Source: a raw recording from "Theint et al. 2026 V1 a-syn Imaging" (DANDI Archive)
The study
Lewy body dementias involve alpha-synuclein aggregates in cortical neurons and impaired visual perception. The authors inject alpha-synuclein pre-formed fibrils, which seed aggregates, or a control solution into primary visual cortex (V1) of Thy1-jRGECO1a mice, then image the awake mice through a cranial window over the following months.

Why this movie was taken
It is one of many recordings of spontaneous and visually evoked activity. Here the awake, head-fixed mouse faces a black screen, 4 months after injection; the file does not say which injection it got. The field is in upper layers of V1. jRGECO1a is a red calcium indicator that brightens in neurons and their processes when they fire; it does not report aggregates. Left: fluorescence, fixed contrast. Right: same field, dF/F against each pixel's 30th percentile in this clip, 0% black to +60% white, smoothed; faint flickering grain is photon noise. Pixels 1.1 µm. The clip is an excerpt, 0 to 59.6 s, 150 frames 0.4 s apart, each averaging 4 raw frames (10 Hz), so fast events are blurred. Frames were rigidly aligned; motion in depth and bleaching are uncorrected. The picture may be rotated or mirrored.

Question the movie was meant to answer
Which cells or processes, if any, change in brightness without visual stimulation, when, how often, and separately or together?

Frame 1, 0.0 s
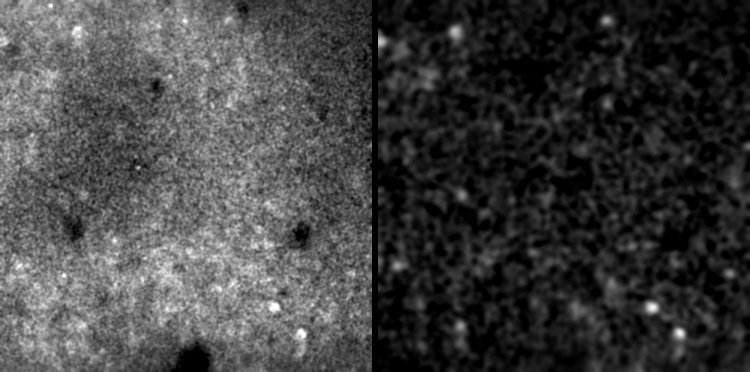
The mouse is awake in front of a black screen, so this patch of upper V1 is running on internally generated and brain-state-related input. In Thy1 lines, expression is mainly in excitatory projection neurons. Spikes open their voltage-gated calcium channels, and jRGECO1a brightens as it binds the calcium, then dims as calcium is cleared; in Thy1-jRGECO1a mice the signal halves in roughly 110 to 180 ms [PMC6181368], so one brief burst should be largely gone a frame later. The diffuse mottled fluorescence is mostly neuropil, the interwoven dendrites and axons of many cells, and the dark gaps are probably blood vessels, which lack indicator. Resting cell bodies barely rise above it, so they are easiest to find when they fire.

The experiment asks how this ongoing activity fares months after seeding alpha-synuclein aggregates. Neither the aggregates nor this mouse's treatment can be read from the signal.

At this moment the network is mostly quiet, with sparse, local activity. A handful of compact sites stand above their own baselines, most strongly two about 40 µm apart. Each is roughly 10 µm across, the size of a small pyramidal soma and wider than a dendrite in cross-section. The neuropil around them shows no comparable rise, so there is no field-wide event. Because the film starts here, these sites may have been caught mid-transient, and only their later decay can separate firing from a slower drift.

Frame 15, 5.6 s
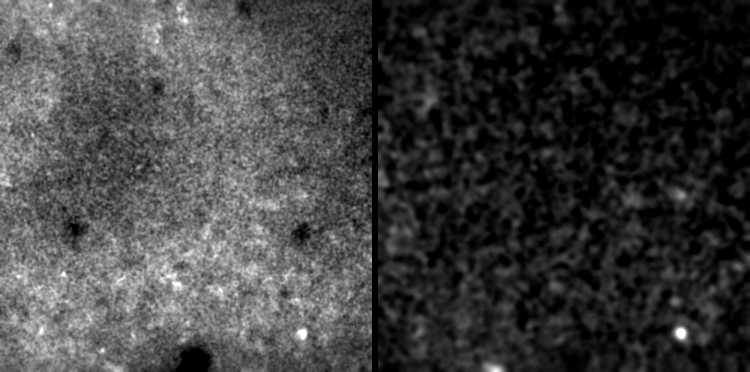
Individual neurons are firing in brief, separate bursts, and the active set turns over from second to second. Both neighbours lit at the start lose about 60 to 80% of their rise by 0.4 s and are at baseline by 0.8 s, as fast as this indicator clears in other Thy1-jRGECO1a mice, so they are calcium transients rather than bleaching or drift.

Some sites repeat. One of those neighbours glowed weakly around 2.8 to 3.6 s, was quiet at 4.8 s, and is now strongly active again without its partner. Elsewhere, two cell-sized sites about 20 µm apart brightened together at 0.8 s, but only one returned, more strongly, at 2.8 s. It still held about half its rise at 3.6 s, too slow for one brief burst, so this cell probably kept spiking. Each pair is therefore probably two cells that sometimes share input. Stronger transients probably reflect more spikes.

The neuropil rose by only about 4% at 0.4 to 0.8 s and a broader patch glowed at 3.6 s, perhaps modest local network activity. Now another site is active beside the large dark gap, probably a vessel, but no strong field-wide event has occurred.

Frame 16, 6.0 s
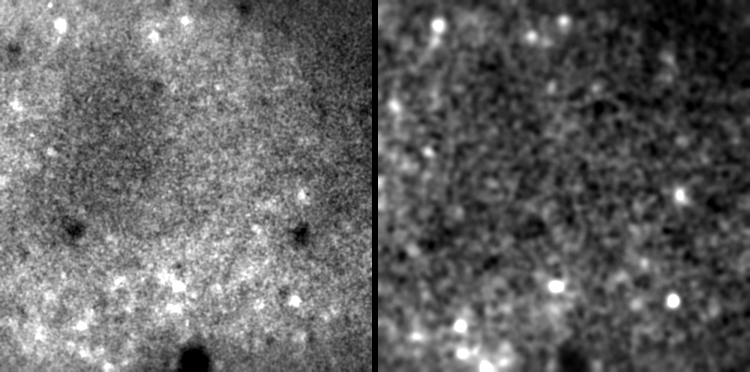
The network has switched within 0.4 s from isolated firing to a shared event, the first in this clip. About a dozen compact sites, probably small pyramidal somata, brighten together in separate parts of the field, against the few active in most of the preceding frames. The neuropil between them also jumps, by about 14% and across the whole field, while the large gap, probably a vessel, stays dark. Many cells, dendrites and axons are therefore probably active at once, perhaps through common recurrent input or a change in arousal or movement, neither of which is recorded here.

Participation is selective. A site weakly active at 5.6 s is now strong, and several members join near the vessel, whereas the strongest earlier site has dropped to near baseline as another lights up close by. That drop in one frame is normal for this fast indicator.

The vessel gaps keep their contrast, which favours calcium entry over a shift in depth. Fine texture is somewhat altered, as widespread activation alone could do, so a small movement accompanying the event is not excluded.

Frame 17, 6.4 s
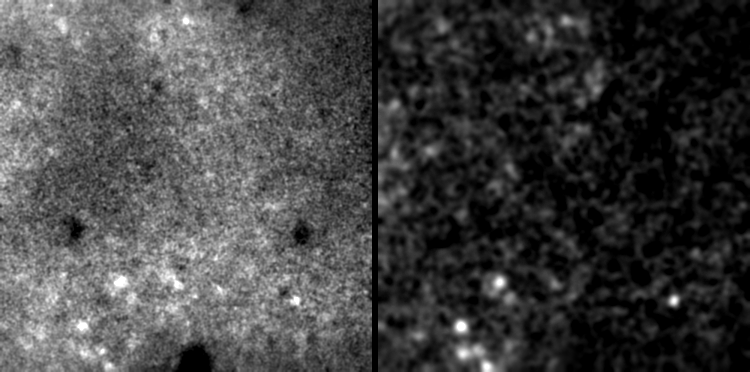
The shared event hands over rather than simply ending. The neuropil falls back to its 5.6 s level within 0.4 s, and many of the sites that joined at 6.0 s, including one of the strongest, are fading or gone. That is what jRGECO1a should do once spiking stops: with a half-decay of roughly 110 to 180 ms in Thy1 lines [PMC6181368], a brief transient loses most of its signal between frames. The broad burst therefore probably lasted well under half a second, and its fast loss is no evidence for a return of focus.

A smaller group keeps firing. Several members near the large vessel stay bright or grow brighter, and an isolated site on its other side holds nearly its full rise. Staying bright through several half-decays implies continued spiking. Another site is newly strong, with a dimmer neighbour, so new cells are still being recruited as the neuropil settles. The mixture of stopping, continuing and starting is hard to produce by one depth shift, and fits a population burst that leaves some cells in prolonged firing.

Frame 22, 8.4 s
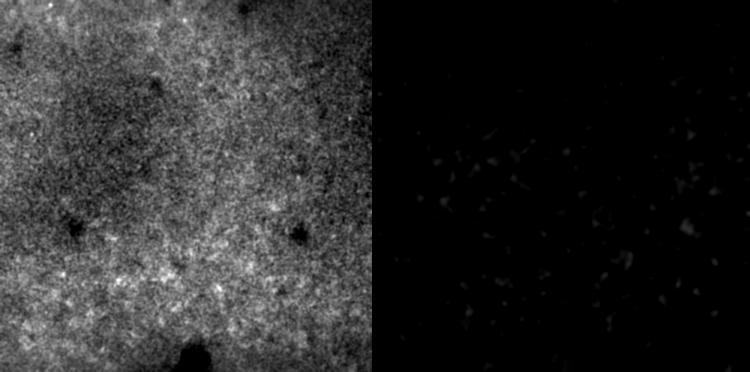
A few neurons keep firing after the burst, then the whole field falls quiet together. The site newly bright at 6.4 s strengthens to a plateau at 7.2 to 7.6 s, far outlasting a single brief transient, so it is probably spiking repeatedly. The group near the large vessel thins out over about a second, one member holding its full rise until 7.2 s; this is slower than calcium clearance and therefore also means continued spiking. Elsewhere, a short row of three cell-sized sites lights together only at 7.2 s, perhaps cells sharing input.

By 8.0 s the persistent site is almost gone, a drop the indicator's fast decay explains. At 8.4 s the neuropil is about 8% below its own baseline, almost equally in every part of the field, and no site is active. The fine texture and the small vessel gaps are preserved, so a large depth shift is unlikely. The diffuse glow has faded while local structure stays, as expected if the dendrites and axons have gone quiet. A pause after the burst is thus plausible, though so uniform a drop could also include a small movement or an optical change, and one event cannot link the two.

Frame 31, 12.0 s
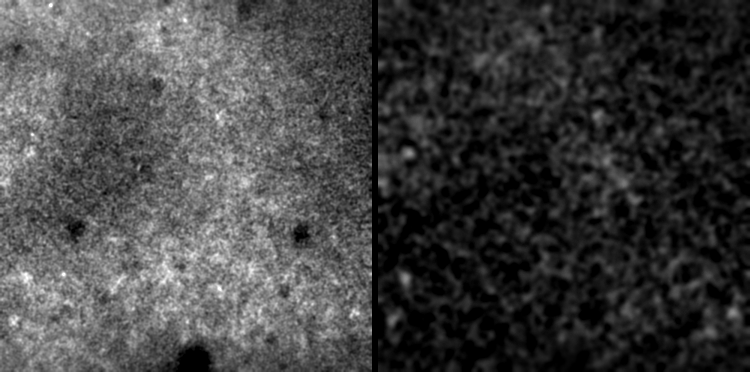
The neurons return to sparse, separate firing as the field-wide dimming lifts. The neuropil sinks to about 12% below baseline at 8.8 s, recovers by 9.6 s, drops some 5% below it at 10.0 to 10.4 s and then rises slightly above it. These reversals are too quick for bleaching. Tissue texture stays intact through them, so shared swings in dendritic and axonal activity are a reasonable reading; a small movement in depth remains possible.

Against this background, one cell-sized site appears at 9.6 s, peaks at 10.0 s and is still bright at 10.4 s while its surroundings are dim, so that neuron was probably firing. It glows weakly again at 12.0 s. Another, far from it, is weak at 9.6 s, undetectable at 10.4 s, strong at 10.8 s and faint again by 12.0 s, suggesting separate bursts. A third appears only at 11.2 s.

Several scattered sites are now modestly bright, but the slight, patchy neuropil rise does not establish a coordinated burst.

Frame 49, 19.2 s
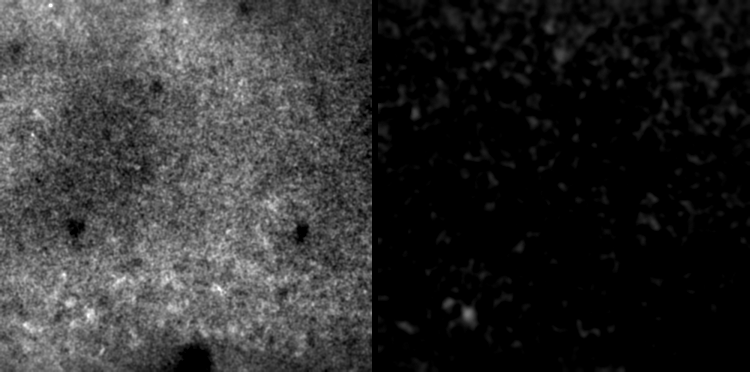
Different neurons keep taking brief turns firing. At 12.8 s several far-apart sites light, one above the large vessel; at 13.2 s that one is still bright, another has joined and a diffuse central patch glows on a modest, broad neuropil rise. By 14.4 s they have faded and others are active, the strongest far across the field. That one is weaker at 15.6 s, undetectable at 16.8 s and faintly back at 18.0 s. Because it returns while its surroundings are dim, repeated firing is more likely than a general brightening. A second site above the large vessel is strong only at 16.8 s, with no comparable rise around it, so it was probably an isolated burst.

Now two neighbours brighten weakly, one more than the other, while the neuropil falls below baseline unevenly: by up to 9% nearer the large vessel and hardly at all farthest from it. Fine texture and vessel gaps are unchanged, so a regional lull in neuropil activity is plausible, and a slight tilt of the brain is not excluded. The pair stands out against this dimming, which supports local calcium entry.

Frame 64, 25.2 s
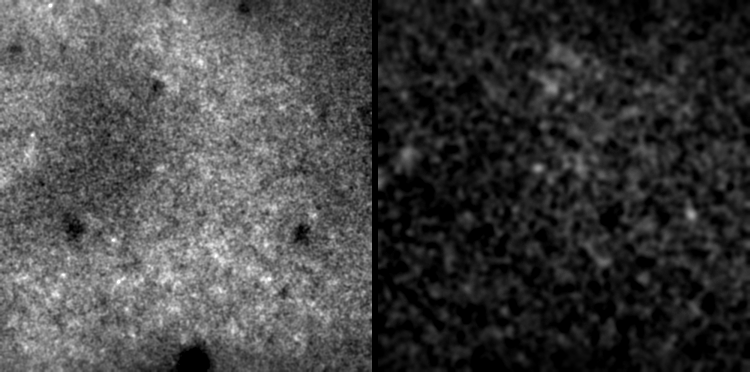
The neurons keep firing in brief, scattered turns on a neuropil level that keeps fluctuating. The stronger of the two neighbours dims by 19.6 s, is brighter than before at 20.0 s and near baseline by 20.4 s, so this cell probably fired two separate bursts while the neuropil stayed low.

Other sites then take over. One on the other side of the vessel is the strongest at 20.4 s and lasts about one frame; a few far apart are weakly active at 21.2 s. A different cell is bright from 22.0 to 22.8 s, long enough to require continued spiking, and at 22.4 s it has a close neighbour and a distant companion. It stays bright as the neuropil dims around it. At 24.0 s a short slanting row lights together, perhaps cells sharing input or segments of one dendrite, and is gone by 25.2 s, when different compact sites and a diffuse patch are active.

The neuropil rises by some 4 to 8% at 24.0 s and again now, dropping between, so it is pulsing rather than staying raised. Vessel gaps and texture do not change, which favours many weakly active processes. No coordinated burst is established.

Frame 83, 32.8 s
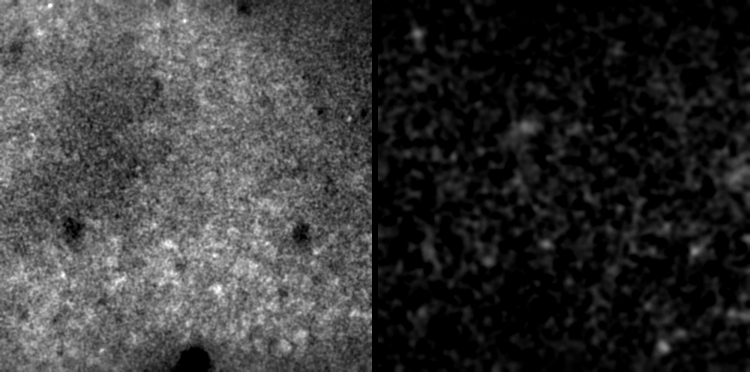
Activity arrives in short, overlapping groups around 30 to 31 s, among many single bursts. Just after the last frame one cell fires strongly at 25.6 s. The neuropil then drifts down, with pulses at 28.0 and 29.2 s that each bring a few sites and a return below baseline between them. At 30.0 s it rises again, most beside the large vessel, and several separated sites light with it. By 30.4 s the neuropil has fallen by about 8%, yet at least four sites are bright, the strongest to one side of the vessel having lasted both frames.

They are replaced rather than simply switched off. At 30.8 to 31.2 s about seven different sites are active, including a row above the vessel and others far across the field, and nearly all are near baseline by 31.6 s. Vessel gaps look the same at 30.4 s as before, favouring calcium entry. So many cells in one frame could still arise by coincidence of their separate firing, so common input is a possibility only. The site above the vessel at 26.4 s is active again near 30 s, so it probably fires repeatedly.

Now a different, weaker set is active, including a diffuse central patch.

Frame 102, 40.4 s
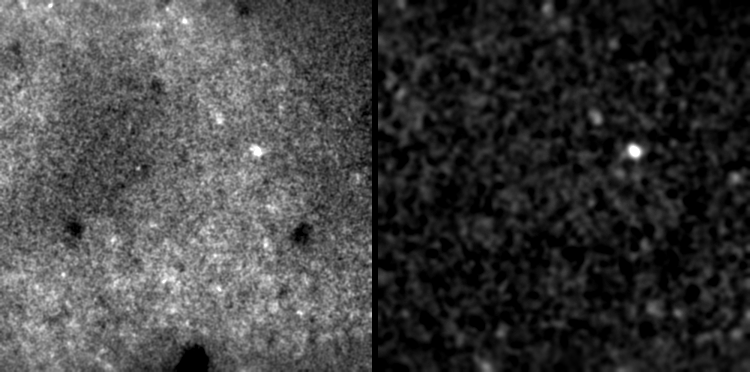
One neuron is now firing strongly and almost alone, with the interval's largest rise, enough to reach the +60% display limit and stand out in the fluorescence itself. It was at baseline at 39.2 s and already half-risen at 40.0 s, so its spikes probably spread over more than one frame. Its neighbours show no comparable rise, and tissue texture and vessel gaps are unchanged, so a burst of spikes is much likelier than refocusing.

Before this the patch was quiet: from 33.2 to 38.8 s the neuropil stayed mostly at or a few percent below baseline, deepest at 33.2 s, with a few sites at 34.8 s. The exception came at 36.8 s, when several separated sites brightened together on a neuropil rise that was gone 0.4 s later; one of the cells stayed lit into 37.2 s. At 39.2 s the neuropil had risen again and another site was active. At 39.6 s a different cell, near the tissue edge, also reached the display limit and then faded over about 0.8 s. Both are now nearly gone as the present cell peaks, so firing still passes between separate elements.

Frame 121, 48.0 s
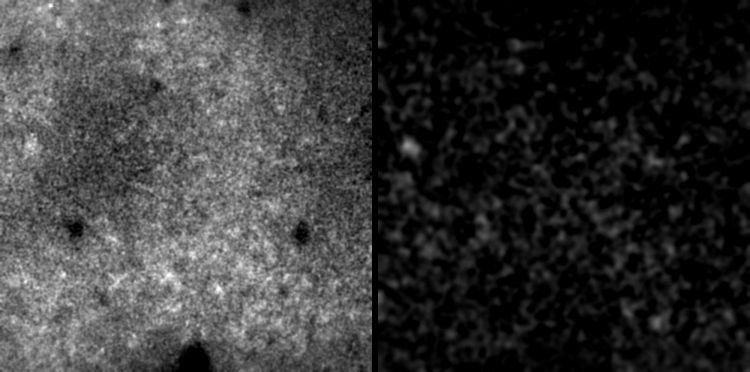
The strongly firing neuron falls silent, and activity passes to a small group and then to scattered cells. That site still has about half its rise at 40.8 s and is at baseline by 41.6 s, while its surroundings are slightly brighter, so a spike burst followed by calcium clearance accounts for it.

At 41.2 s about five separated sites brighten, several of them near the large vessel, with a local neuropil rise. Most fade by 41.6 s, but the one beside a small vessel-like gap holds its level before dropping at 42.0 s, and it is weakly back at 44.0 to 44.4 s, so it fires repeatedly. Another, active at 44.0 s, returns faintly at 46.8 s. The most prolonged firing is in a cell that stays bright from 43.6 to 44.8 s, far longer than one transient, while the neuropil falls around it. Single sites are active at 42.0 and 45.6 s.

The neuropil swings by about 5% from frame to frame, low at 45.2 s, up at 45.6 s, then down again, without loss of tissue texture. Now one broader patch stands out, perhaps a soma or local neuropil, far from the earlier strong site.

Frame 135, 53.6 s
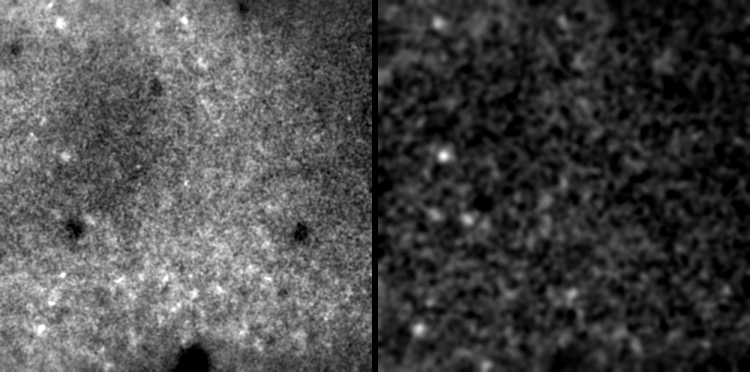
Several neurons now brighten together on a broad neuropil rise, after weaker pulses. The broad patch at 48.0 s is gone by 48.8 s. At 49.2 s the neuropil rises by about 5% and several separated sites light with it; 0.4 s later all have faded. A distant compact site takes a turn at 50.0 s, the neuropil pulses again at 50.4 s with almost no sites, and by 50.8 s nearly all the tissue is below baseline. At 51.6 s a site beside a small vessel-like gap brightens with a dimmer neighbour, at 52.0 s a cell on the far side of the large vessel fires alone, and at 52.8 s another near the tissue edge fires strongly and almost alone.

At 53.6 s that last cell is still bright after 0.8 s, which requires continued spiking; the one from 51.6 s has returned, and new sites join, including one very strong newcomer. The neuropil has climbed by about 8% within 0.8 s across the field, so shared input or arousal could be recruiting many processes. Vessel gaps and tissue texture are unchanged, so refocusing is not needed to explain it. Only about six sites are active, so this is not yet an established network burst.

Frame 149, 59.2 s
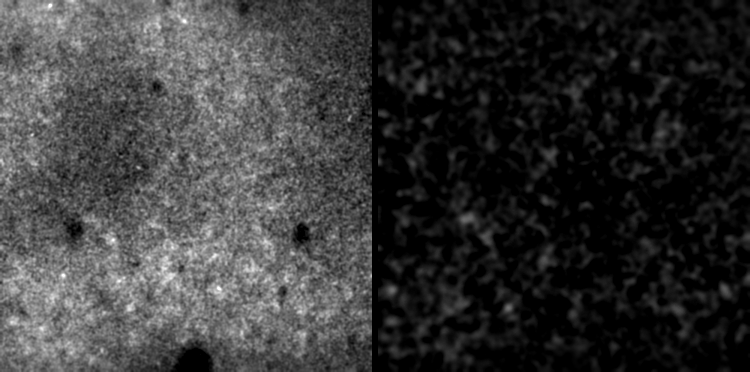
The neurons enter the longest joint episode of the clip, from 54.0 to 56.4 s. The very strong newcomer of 53.6 s is gone by 54.0 s, as a brief transient should be, while cells at the opposite tissue edge start firing and hold for about two seconds. At 54.8 s the neuropil rises by about 5%, most beside the large vessel, and eight or nine sites are active at a time until 56.4 s, far above the usual one. The neuropil is back near baseline by 55.6 s, so the cells fire on without it.

They start and stop at different times: a strong cell above the vessel begins at 55.2 s and dims over a second, others peak at 56.0 s, and one edge site is strongest at 56.4 s after its close neighbour drops out. Staggered timing means separate spike trains, perhaps started by common input, and not one focus change. About ten of these sites also fired in the 6.0 to 7.2 s episode, where chance would give two or three, so a similar group of cells has probably been recruited twice.

The neuropil rises again by 57.2 s; at 57.6 s one cell fires strongly, and at 58.4 s a two-lobed site and a distant one fire. By 59.2 s the neuropil is near baseline and the clear sites have gone, a return to quiet with unchanged tissue texture.

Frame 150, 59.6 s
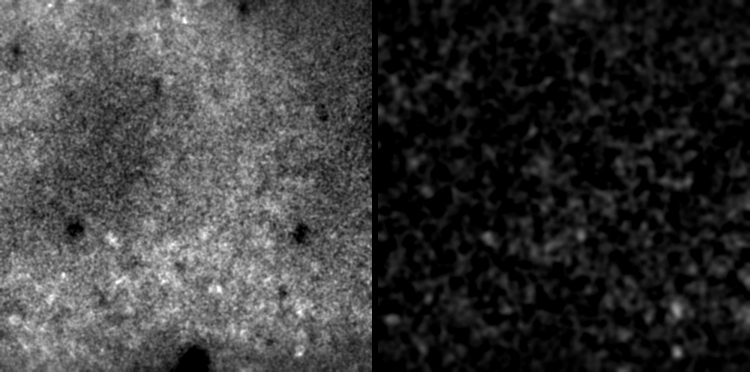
Two separate cell-sized sites about 45 µm apart, to one side of the large vessel, may be starting to fire, but the evidence is weak. Both rise modestly within 0.4 s, well short of the strong transients at 40.4 or 52.8 s, and a fainter site appears farther away. One of the two was also weakly active at 57.6 s, so it may be firing again. The neuropil recovers only slightly and patchily, so no shared burst is visible, and because the clip ends here, no decay can test these rises.

Over the minute, most activity is brief, local and separate, with many sites repeating. Two episodes stand out from that: the sudden burst at 6.0 s with its tail to 7.6 s, and the staggered one from 54.0 to 56.4 s, which share many cells and suggest occasional common input. Field-wide neuropil swings probably reflect changing activity in many processes at least partly, since tissue texture mostly survives them, although small depth movements cannot be excluded. Nothing here reveals whether alpha-synuclein seeding shaped this pattern.

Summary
Pyramidal neurons in upper V1 stay active without a visual stimulus, driven by internal and brain-state input. When they spike, calcium enters and jRGECO1a brightens, then dims within a few hundred milliseconds as calcium is cleared. In this clip, compact sites about 11 µm across, probably mostly small somata, fire in brief turns, typically about one at a time. Two neighbours are active at 0.0 s, and only one returns strongly at 5.6 s. At 6.0 s about a dozen sites and the neuropil, by some 14%, rise together; the neuropil falls back by 6.4 s but several cells fire on until 7.2 to 7.6 s. The field then dims evenly to 12% below baseline at 8.8 s. Scattered firing follows, with small groups at 30.0–31.2 and 41.2 s and strong single transients at 39.6 and 40.4 s. From 54.0 to 56.4 s a second joint episode unfolds with staggered timing, reusing many cells of the first. Neuropil swings of about 5 to 10% run throughout; tissue texture mostly survives them, which favours changing activity over large depth shifts. The clip ends with weak, untested rises at 59.6 s.

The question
Largely answered. Cell-sized sites do brighten without stimulation, about two thirds of the time for a single 0.4 s frame and rarely for more than a second, and mostly separately. About three quarters of the 83 clearest sites brighten more than once, a rough figure because weak rises approach the noise. Firing that outlasts one transient is seen from 6.4 to 7.6 s, 22.0 to 22.8 s and 43.6 to 44.8 s. They act together beyond what shuffling their separate firing in time would give at 6.0 to 6.4 s and around 55 to 56 s; the smaller groups at 30.4 to 31.2 s could be coincidence. A small focus contribution at 6.0 and 54.8 s is not excluded, since fine texture also changes there. Exact rates, spike numbers and the source of the neuropil swings remain unresolved, as does any effect of the injection.

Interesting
1. The episodes at 6.0–7.2 and 54.0–56.4 s share about ten sites, against two or three expected by chance. A recurring ensemble is likely, as described for spontaneous activity in layer 2/3 of V1 [PMC8376248]; a shared arousal or movement trigger could recruit the same cells. I am moderately confident of the recurrence, not of its cause. Longer recordings with pupil and running measured would test it.

2. After the first burst, the neuropil falls evenly by 8 to 12% at 8.4 to 8.8 s with texture preserved. A network-wide pause is possible, but so uniform a drop could also be optical or a small movement; confidence is low, and the second episode is not followed by a comparable trough. An activity-independent second fluorophore would separate these.

3. A broad patch at 47.6–48.0 s also appears faintly at about the same place at 3.6 and 25.2 s. It could be one soma or a local neuropil domain reactivating; confidence is low. Sparse labelling would show which structure glows.

